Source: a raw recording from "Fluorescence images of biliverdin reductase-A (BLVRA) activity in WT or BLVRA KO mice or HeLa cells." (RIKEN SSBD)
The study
The near-infrared calcium indicator NIR-GECO1 needs biliverdin as its chromophore, and BLVRA converts biliverdin to bilirubin. SV40 large T-immortalised mouse embryonic fibroblasts, wild type or Blvra-/-, were imaged before and after 1 µM ionomycin, a Ca2+ ionophore.

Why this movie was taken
It is one Blvra-/- recording in a set comparing the genotypes. Cells express NIR-GECO1-P2A-EGFP. Left, grey: NIR-GECO1 (635 nm excitation), an inverse indicator that dims when Ca2+ rises; weak signal may include autofluorescence. Right, green: free EGFP (488 nm), an expression reference, not a calcium sensor. Same field, one confocal plane, 20x, 1.242 µm/pixel; 40 frames over 0-917 s, about 20 s apart at first, later about 25 s. Ionomycin treatment is inferred (the archive labels the file only as before addition), with addition placed between the third and fourth frames (41-61 s), where the field jumped 8 µm; focus may also have shifted. The jump was removed by translation and cropping. Light smoothing, fixed contrast per channel, gamma 0.7, no bleach correction; brightness cannot be compared between panels or movies.

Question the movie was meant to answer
Does NIR-GECO1 signal in Blvra-/- fibroblasts change after ionomycin, how and when, relative to EGFP?

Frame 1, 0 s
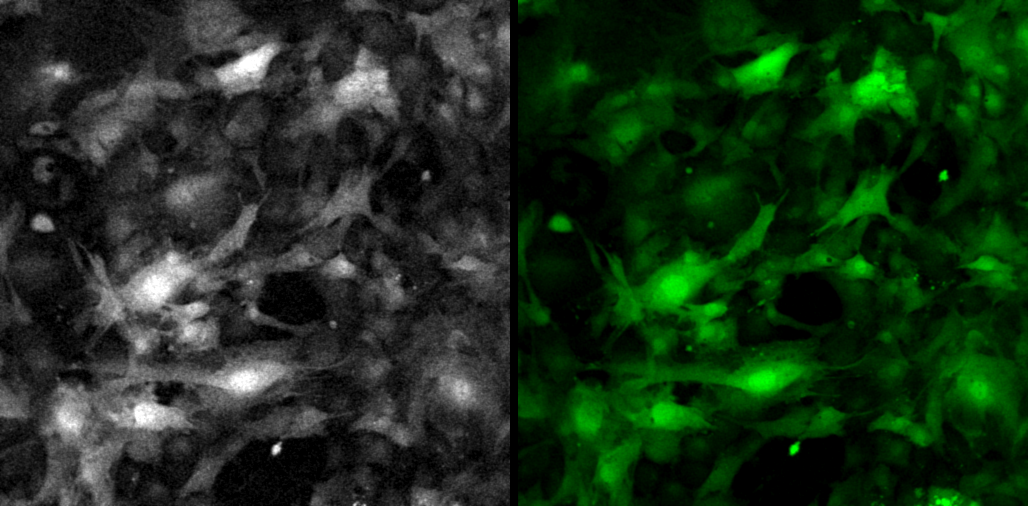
These mouse fibroblasts make NIR-GECO1 and EGFP from one transcript, with P2A separating the two proteins during translation. EGFP builds its own chromophore, but NIR-GECO1 must bind biliverdin, which heme oxygenase makes from heme. BLVRA normally reduces biliverdin to bilirubin, so its loss should leave more biliverdin to fill the sensor; this movie alone cannot show that without wild-type cells.

Resting fibroblasts generally hold cytosolic Ca2+ near 100 nM, as pumps export it or load it into the ER. Ionomycin will carry Ca2+ down these gradients, from the stores and, if the medium contains Ca2+, from outside. Ca2+ binding to the sensor's calmodulin domain should then dim NIR-GECO1 but not EGFP.

Now, before the inferred addition, spindle-shaped and stellate cells are spread in a crowded, overlapping layer, with long processes intact. Near-infrared signal fills cell bodies and processes and largely matches EGFP cell by cell, as expected if much of it is biliverdin-loaded sensor; autofluorescence probably adds to the faintest cells. Brightness varies widely, probably with expression and cell thickness, since thick cell centres outshine thin extensions. The bright near-infrared signal fits low resting Ca2+, but one frame cannot measure it; the coming change within each cell will be more informative.

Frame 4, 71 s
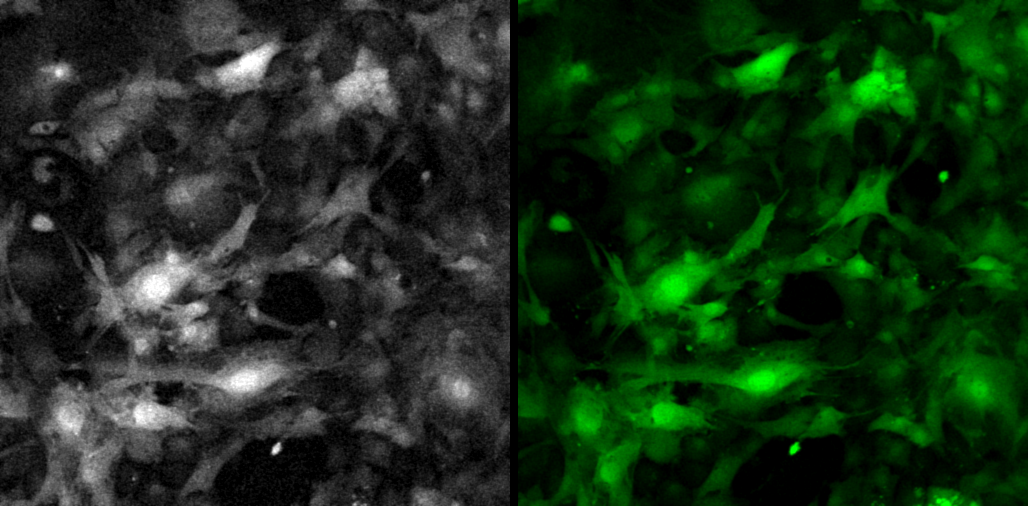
The fibroblasts show no clear calcium response yet, at a recorded time of 61 s, no more than 20 s after the inferred ionomycin addition. NIR-GECO1 stays bright in the same cell bodies and processes, and its match with EGFP persists cell by cell. Both signals rise slightly in cells toward one side of the field and fall slightly toward the other, which points to a small tilt or focus change rather than calcium.

A large Ca2+ rise throughout the cytosol should have dimmed NIR-GECO1 alone. The ionophore probably still has to mix through the medium and enter membranes, and at first Ca2+-ATPases and mitochondria may remove what leaks in. In two sister recordings of the same genotype NIR-GECO1 has already fallen by more than half in the first image after the inferred addition, so sensor kinetics alone probably do not explain the wait; ionomycin may simply have arrived late in this interval. A small rise could also be hidden by noise or by autofluorescence. Stable EGFP and unretracted processes argue against cell lysis or gross leakage, so these cells still provide a usable baseline.

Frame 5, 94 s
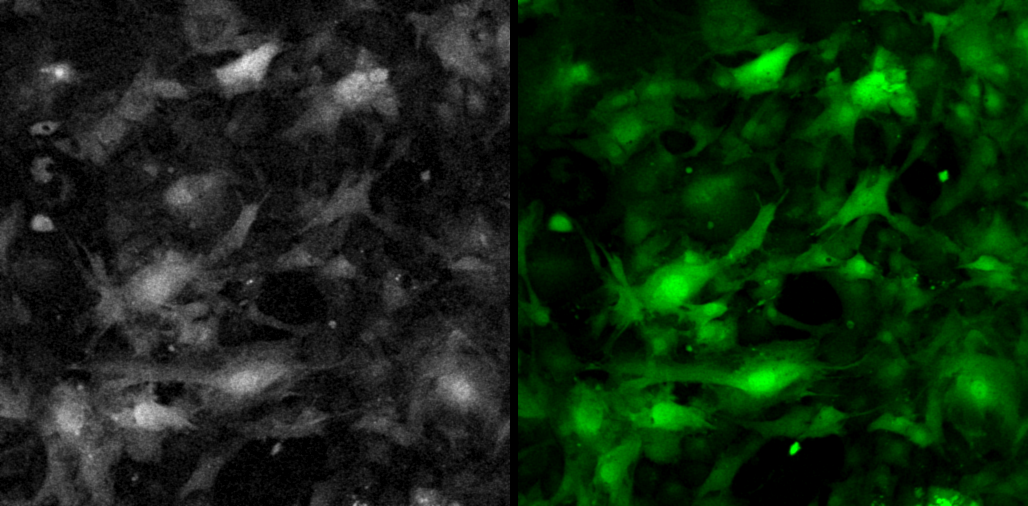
Cytosolic Ca2+ has probably now risen in many of these fibroblasts, 20-40 s after the inferred ionomycin addition. NIR-GECO1 dims within one 20 s interval in cell bodies and processes, to a median of about 60% of its starting level, while EGFP in the same cells hardly changes. That mismatch argues against sensor loss, leakage or a shared focus shift. Gradual bleaching also fits poorly with a sudden drop after a nearly steady baseline. Ionomycin is probably now releasing stored Ca2+, perhaps with entry from outside, faster than pumps can clear it. Ca2+-bound calmodulin then shifts the sensor, with biliverdin still attached, into its dimmer state.

The response is uneven: the clustered cells and the long spindle cell lose about half their signal, but a broad cell near the lower right and some rounded, blurred cells lose much less. Local ionophore delivery, store content or pump capacity could differ. Three compact cells along the left margin keep most or all of their near-infrared signal; two of them carry little EGFP, so their signal may be largely autofluorescence. Such stable signal argues against a uniform fall in illumination. A compact body in a cell-free gap dims too, but it carries EGFP and is probably a sensor-filled cell or fragment. Cell outlines stay intact.

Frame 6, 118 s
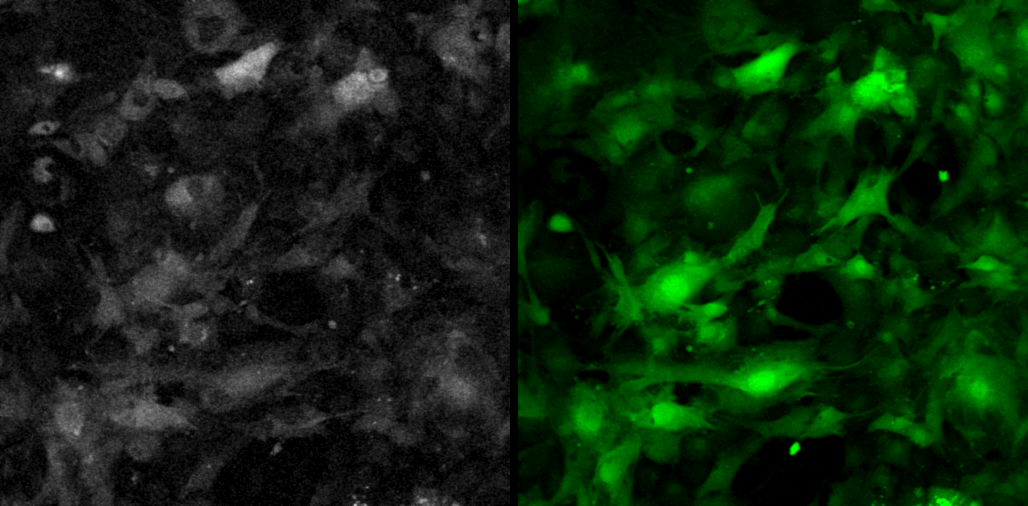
The Ca2+ rise is deepening and probably includes the nuclei. Across the brighter cells NIR-GECO1 falls to a median of about 37% of its starting level, and to about 20% in the centres of the main cluster and the long spindle cell, while EGFP there stays nearly constant. The spindle cell and the broad cell beneath it lose most of the extra brightness of their centres. In a few others, including the rounded cell at the upper edge, where the change had just begun 20 s earlier, a dark nucleus now stands out inside a brighter rim. A ring about 15-20 µm across also appears within the bright lobed cell near the upper-right edge. EGFP shows no matching hollows, so a focus shift or new vacuoles are unlikely.

Ca2+ crosses nuclear pores readily in other cells [PMC1950097], so sensor in the nucleus should dim along with cytosolic sensor. The remaining perinuclear and granular signal may be autofluorescence or sensor in compartments that Ca2+ affects less, which would make nuclei look darker.

The broad cell near the lower right, which had barely changed, now drops by about half, so it was slow rather than unresponsive. The compact cells at the left margin and the bright upper cell remain relatively bright, so the response is still uneven. Intact processes argue against lysis.

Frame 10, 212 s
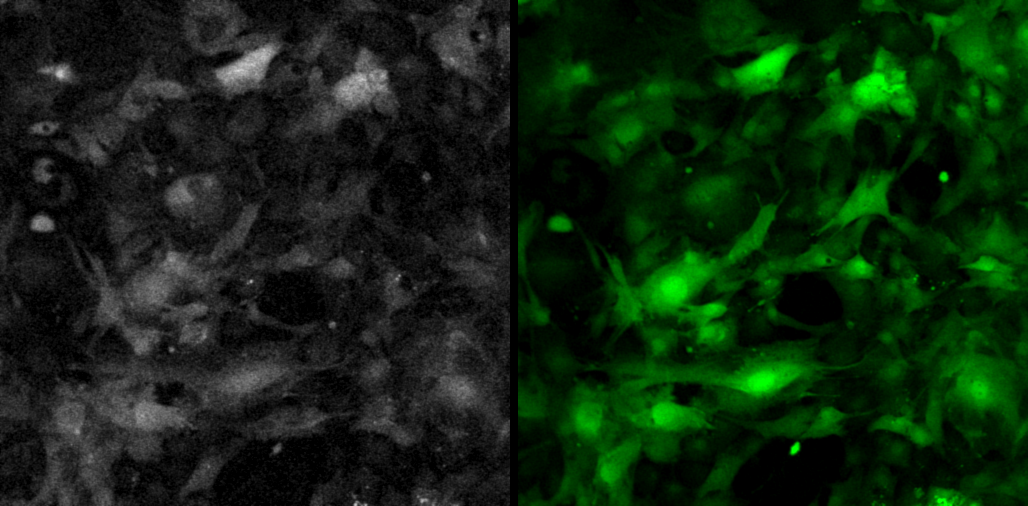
The fibroblasts have passed the fast phase of the Ca2+ rise and probably now hold a raised, slowly easing level. NIR-GECO1 shows no further general fall after a recorded time of 102 s, although the slow broad cell near the lower right reached its minimum about 20 s later. Instead it brightens modestly and gradually in the clustered cells and the centre of the long spindle cell, from about 21% to 28% of its starting level by 182 s, while EGFP there stays nearly constant. The recovery is incomplete, so Ca2+ probably has not returned to rest. As ionomycin empties the stores, release should slow, letting plasma-membrane pumps and mitochondria catch up, while continued leak or entry from outside could sustain the plateau.

Nuclear hollows soften only slightly, including one in the small upper-left group, as expected if nuclear Ca2+ falls with cytosolic Ca2+. The stellate cell on the right stays dim in NIR-GECO1 despite strong EGFP, so recovery is uneven. Partial reversal in the cluster argues against bleaching or biliverdin loss as the main cause of the earlier dimming.

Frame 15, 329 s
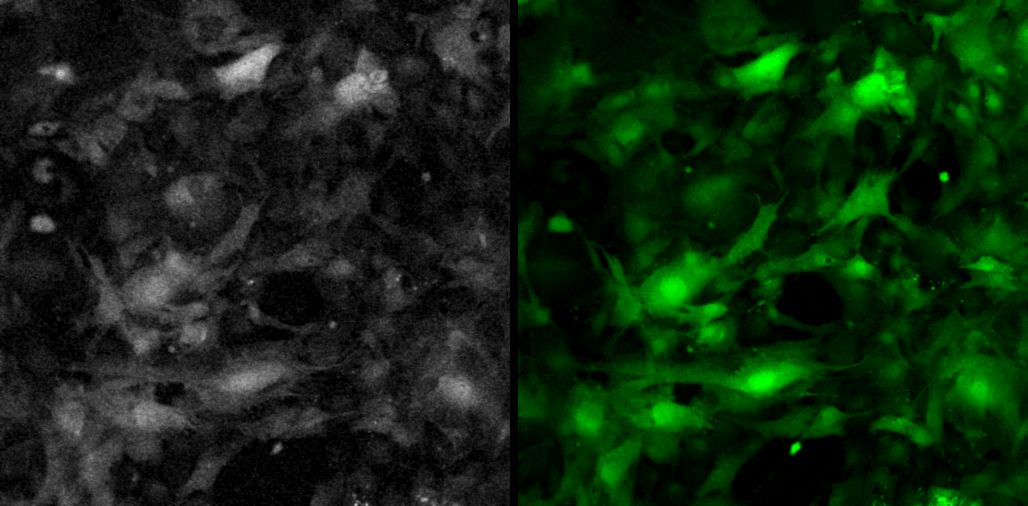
These fibroblasts are probably still clearing Ca2+, slowly and unevenly, rather than holding a flat plateau. Between 182 and 305 s NIR-GECO1 brightens gradually in the main cluster and in the long spindle cell, whose centre rises from about 29% to 42% of its starting level and again stands out from its thinner ends. The broad cell near the lower right regains most, from about 48% to 68%. EGFP in these cells stays within about 5% of its earlier level, so changes in focus, thickness or expression explain this poorly. As Ca2+ leaves the sensor's calmodulin domain, the biliverdin-bound chromophore should return to its brighter state. The spindle cell's centre probably includes its nucleus, so nuclear Ca2+ is probably falling too.

The stellate cell on the right recovers hardly at all despite strong EGFP, perhaps because its Ca2+ entry still outpaces its pumps. Slow loading of new sensor with biliverdin could add to the brightening, but need not be invoked. The ring in the bright upper-right cell persists in NIR-GECO1, whereas the EGFP lobes of this cell have been there since before ionomycin. It therefore reads better as a lasting nuclear hollow than as a bleb or vacuole formed in response. Cell outlines change little, so the ionophore is not causing widespread collapse.

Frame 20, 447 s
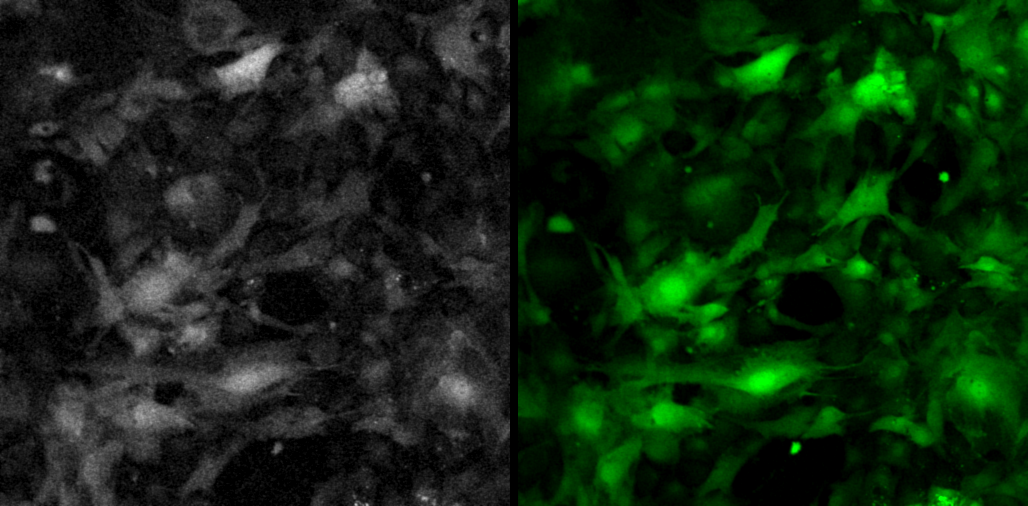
The fibroblasts are still clearing Ca2+, but the recovery is slowing toward a balance between leak and removal. From 305 to 422 s NIR-GECO1 gains only about half as much as over the previous two minutes relative to EGFP. It still rises clearly in the main cluster (about 36% to 40% of its starting level), in the long spindle cell (42% to 48%), in the broad lower-right cell (68% to 77%) and most in a small cell at the lower edge of the cluster. EGFP in these cells is steady. With stores probably depleted, pumps now seem nearly to match any remaining ionophore-driven entry. Ca2+ need not be back at rest: this sensor is uncalibrated here, and slow bleaching could hide some recovery.

No second wave of dimming appears, so these cells show neither renewed Ca2+ overload nor obvious synchronous oscillations, although brief spikes could fall between frames. The stellate cell remains dim relative to its EGFP, so differences between cells persist.

The hollow of the ring in the upper-right cell starts to fill in NIR-GECO1, as the falling Ca2+ would predict, while the cell's EGFP lobes stay almost as they were. At one margin of the largest cluster cell two small EGFP-filled beads become distinct as a gap opens beside it, probably blebs or remnants of a retracting edge. EGFP is retained, so membranes appear largely intact.

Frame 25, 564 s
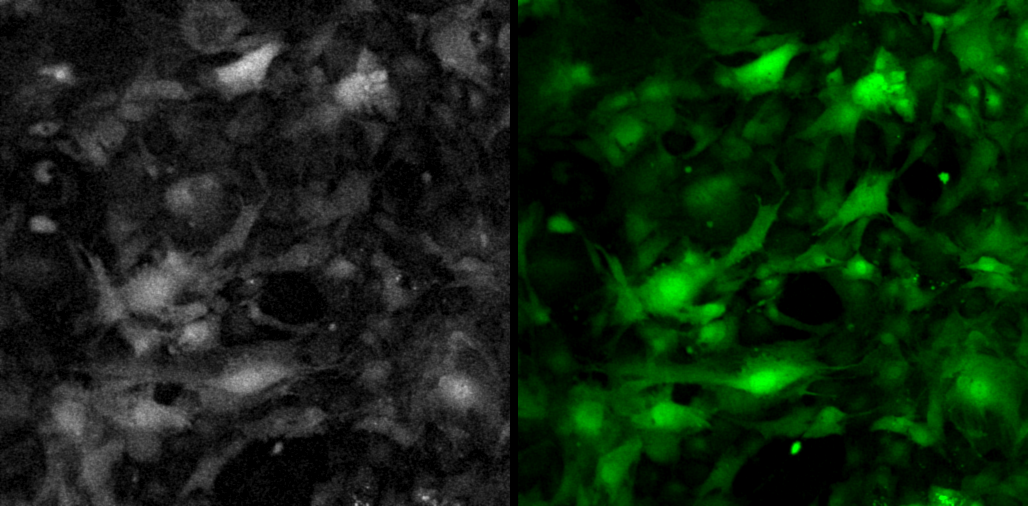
The fibroblasts have now come close to balance. From 422 to 546 s NIR-GECO1 in the long spindle cell and the broad cell below it hardly changes, the main cluster and the lower-right cell gain only 2-3% of their starting level, and EGFP is equally steady. Ca2+ leak and removal therefore probably nearly match, although slow bleaching could mask some further recovery. One small cell at the lower edge of the cluster is later than its neighbours: its NIR-GECO1 is still rising while its EGFP falls slightly, so it is probably still clearing Ca2+.

This near-steadiness also tells us about the chromophore. If biliverdin were still filling empty sensor quickly, NIR-GECO1 should keep climbing strongly against EGFP, and it does not. New loading is therefore probably too slow to explain much of the earlier recovery, which favours falling Ca2+, unless bleaching happens to offset it.

The stellate cell stays dim, at about 32% of its own starting signal, and the process linking it to a neighbour thins to a fine thread, which suggests a slow local retraction. The upper-right cell keeps the lobes it had before ionomycin. Retained EGFP and mostly intact processes elsewhere argue against delayed, widespread lysis.

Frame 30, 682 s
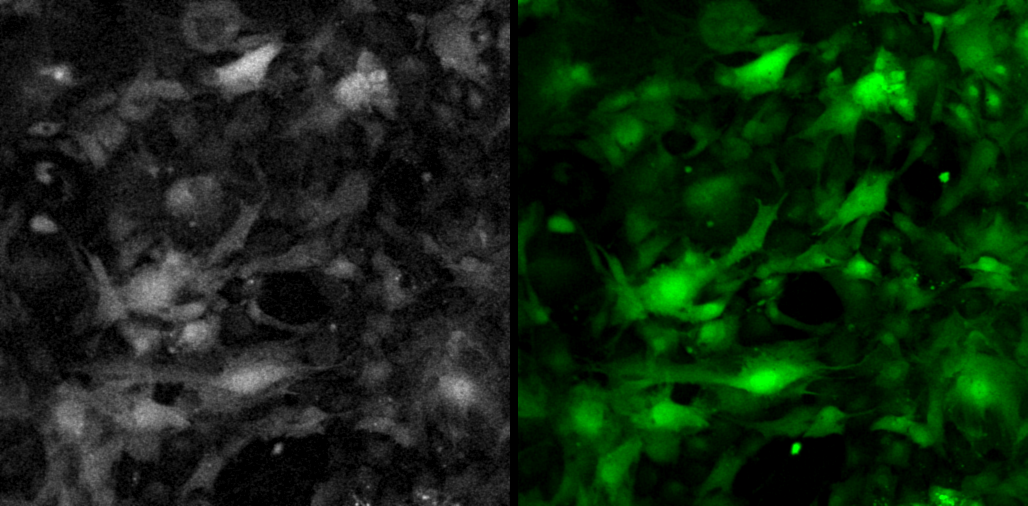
The stellate cell pulls away from its neighbour. The thread between them breaks up and parts between about 619 and 668 s, and the cell body draws in on that side while its EGFP grows denser, as expected if a similar amount of EGFP is packed into a more compact body. Its NIR-GECO1 remains at about a third of its own starting level. It was clearly bright before ionomycin, so poor biliverdin loading from the start would not explain its dimness. Persistently raised Ca2+ could activate myosin light-chain kinase and weaken adhesions, driving the retraction, but nothing here reports contractility, and the neighbour may have pulled too.

The other fibroblasts hold nearly the same balance between Ca2+ leak and removal as they did four minutes earlier. NIR-GECO1 in the main cluster, the long spindle cell and the broad cells below is at most 2% of its starting level higher than at 546 s, and the ratio to EGFP shows no clear change over the interval. A steady level can come from pumps offsetting a continuing ionophore leak, or from a leak that has itself faded. A slow Ca2+ drift cancelled by bleaching is possible but would need a close match. Retained EGFP still argues against lysis.

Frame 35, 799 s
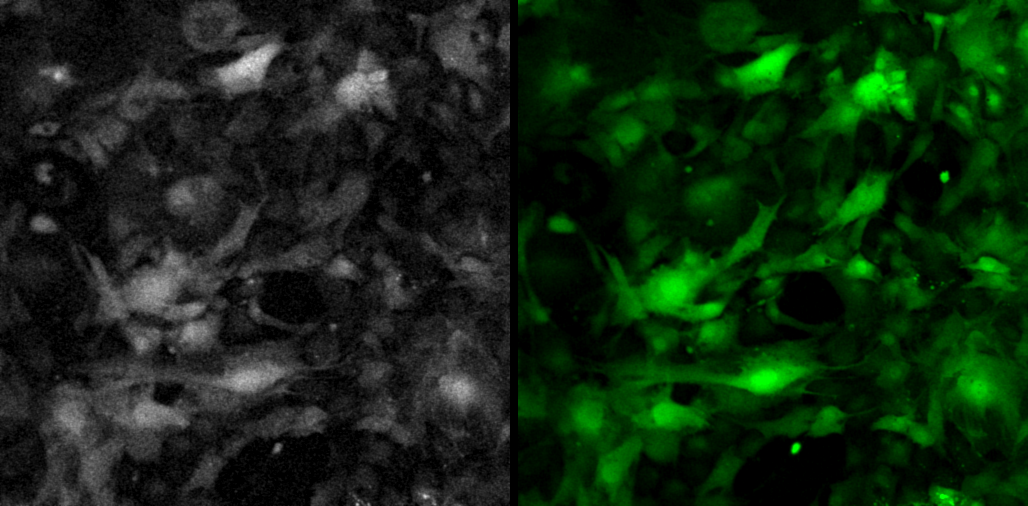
Most fibroblasts keep cytosolic Ca2+ nearly steady, with no second rise and at most a slow further recovery. From 668 to 793 s NIR-GECO1 in the main cluster, the long spindle cell and the broad cells below rises by no more than about 2% of its starting level, while EGFP in most of them holds.

A steady level does not require strong ionophore leak to continue. If serum proteins or the many cell membranes have taken up much of the ionomycin, a weak leak would need little extra pumping, and Ca2+ could now be close to rest. An uncalibrated sensor cannot separate that from active balance at a raised level.

The stellate cell goes on retracting: the stump of its broken process withdraws and its body becomes narrower and denser. Both EGFP and NIR-GECO1 brighten in its centre, so most of its NIR-GECO1 gain probably reflects compaction; against EGFP the sensor recovers only slightly. The upper-right cell changes little and keeps its original lobes. Retained EGFP and mostly unchanged processes elsewhere still argue against widespread lysis.

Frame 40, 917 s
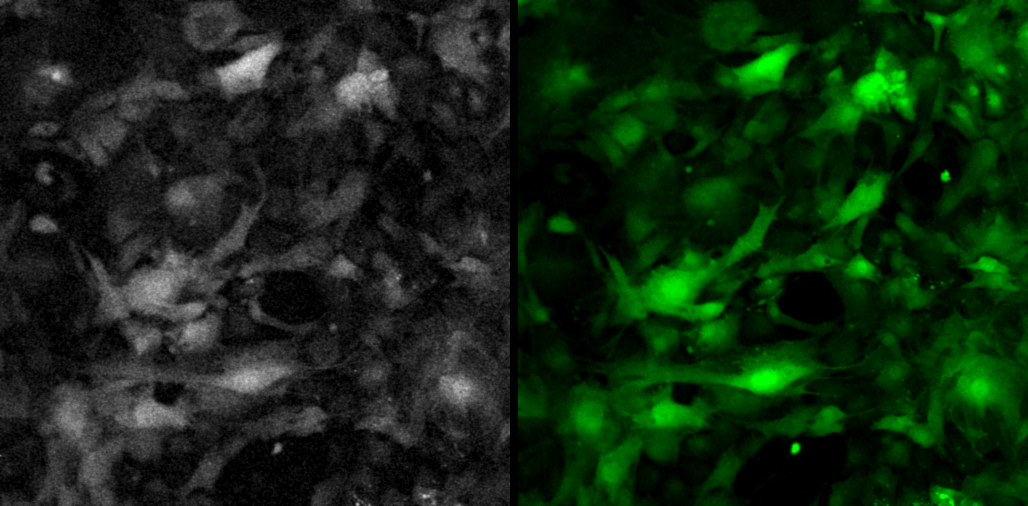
The fibroblasts end the recording in a near-steady Ca2+ state that is still easing very slowly, if at all. From 793 to 917 s NIR-GECO1 gains about 1-3% of its starting level in the main cluster, the long spindle cell and the broad cells below, with EGFP nearly steady in most and a little brighter in the lower-right cell. The rounded cell at the upper edge keeps a dark nuclear hollow, though a shallower one than just after ionomycin. A small ring-like cell at the left margin looks filled in the last image, but its hollow was there before ionomycin and its EGFP is faint, so this says little about nuclear Ca2+. The stellate cell's body compacts further and brightens in both signals. The upper-right cell keeps its lobes.

Over the whole movie, these Blvra-/- cells dimmed NIR-GECO1 relative to EGFP between 61 and 102 s, recovered in part, mostly by about 422 s, then crept up only slightly. The ratio ended near 58% of its starting value in the bright cells. Their sensor therefore probably carried enough biliverdin to report a Ca2+ rise. Whether BLVRA loss improved that requires wild-type cells, and a vehicle control would test whether addition itself contributed.

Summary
These Blvra-/- fibroblasts make NIR-GECO1, which needs biliverdin to fluoresce and dims when its calmodulin domain binds Ca2+, together with EGFP, which reports expression but not Ca2+. Times here are recorded times. Up to 61 s, NIR-GECO1 stayed bright and largely matched EGFP. By 81 s it had dimmed to a median of about 60% in the brighter cells, and by 102 s to about 37%, while EGFP barely changed. Ionomycin, inferred to arrive at 41-61 s, probably released stored Ca2+, perhaps with entry from outside, faster than pumps could remove it. Darkened nuclei suggest that Ca2+ rose there too.

From 102 to about 422 s, NIR-GECO1 brightened gradually but incompletely, most in a broad lower-right cell and clearly in the main cluster and the long spindle cell. Pumps were probably catching up as stores emptied and ionophore leak declined. The signal then rose only very slowly to 917 s, with no second general response. Whether Ca2+ had reached rest or a raised balance is unknown. Retained EGFP argues against widespread lysis, although a stellate cell lost its link to a neighbour and contracted.

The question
Partly answered. NIR-GECO1 fell relative to EGFP after the inferred addition: 61-102 s shows the drop, 102-422 s most of the partial recovery, and 422-917 s a near-steady level with a slow further gain, ending near 58% of the starting ratio. The loss and return in the same cells, with stable EGFP, favour a reversible Ca2+ response over bleaching, expression change or leakage. Two sister Blvra-/- recordings show the same step, to about 41-42%, and partial recovery, to about 64% and 49%, with EGFP steady. Addition time is inferred, the sensor is uncalibrated, and focus at the two wavelengths could differ. The movie cannot show whether losing BLVRA improves the response. The two wild-type recordings checked also dim, but one has an EGFP step at addition and in the other cells retract and lose most EGFP, so neither is a clean comparison; matched wild-type and vehicle recordings are needed.

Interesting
1. The stellate cell had clear NIR-GECO1 at 0 s, so poor loading from the start is an unlikely cause of its later dimness. Its link to a neighbour thinned by 546 s and parted at about 619-668 s; its body then became denser in both signals. Persistent Ca2+ could drive both the dimness and the retraction (moderate to low confidence); test with a second Ca2+ indicator, late chelation and myosin inhibition.

2. Hollows appear in NIR-GECO1 at 81-102 s without matching EGFP hollows: in the upper-edge cell, in the upper-left group and as a ring in the upper-right cell, whose EGFP lobes predate ionomycin. They become shallower as the cells recover. Nuclear Ca2+ rise against a brighter perinuclear background fits all three (moderate confidence for the upper-edge cell, lower for the ring); test with nucleus-targeted sensor, a DNA stain and untransfected cells.

3. Three compact cells at the left margin kept most or all of their near-infrared signal while their neighbours dimmed. Two have very little EGFP, so autofluorescence is likely; the third may be dead or poorly responsive (moderate to low confidence). They argue against a fall in illumination; test with a viability dye and untransfected cells.

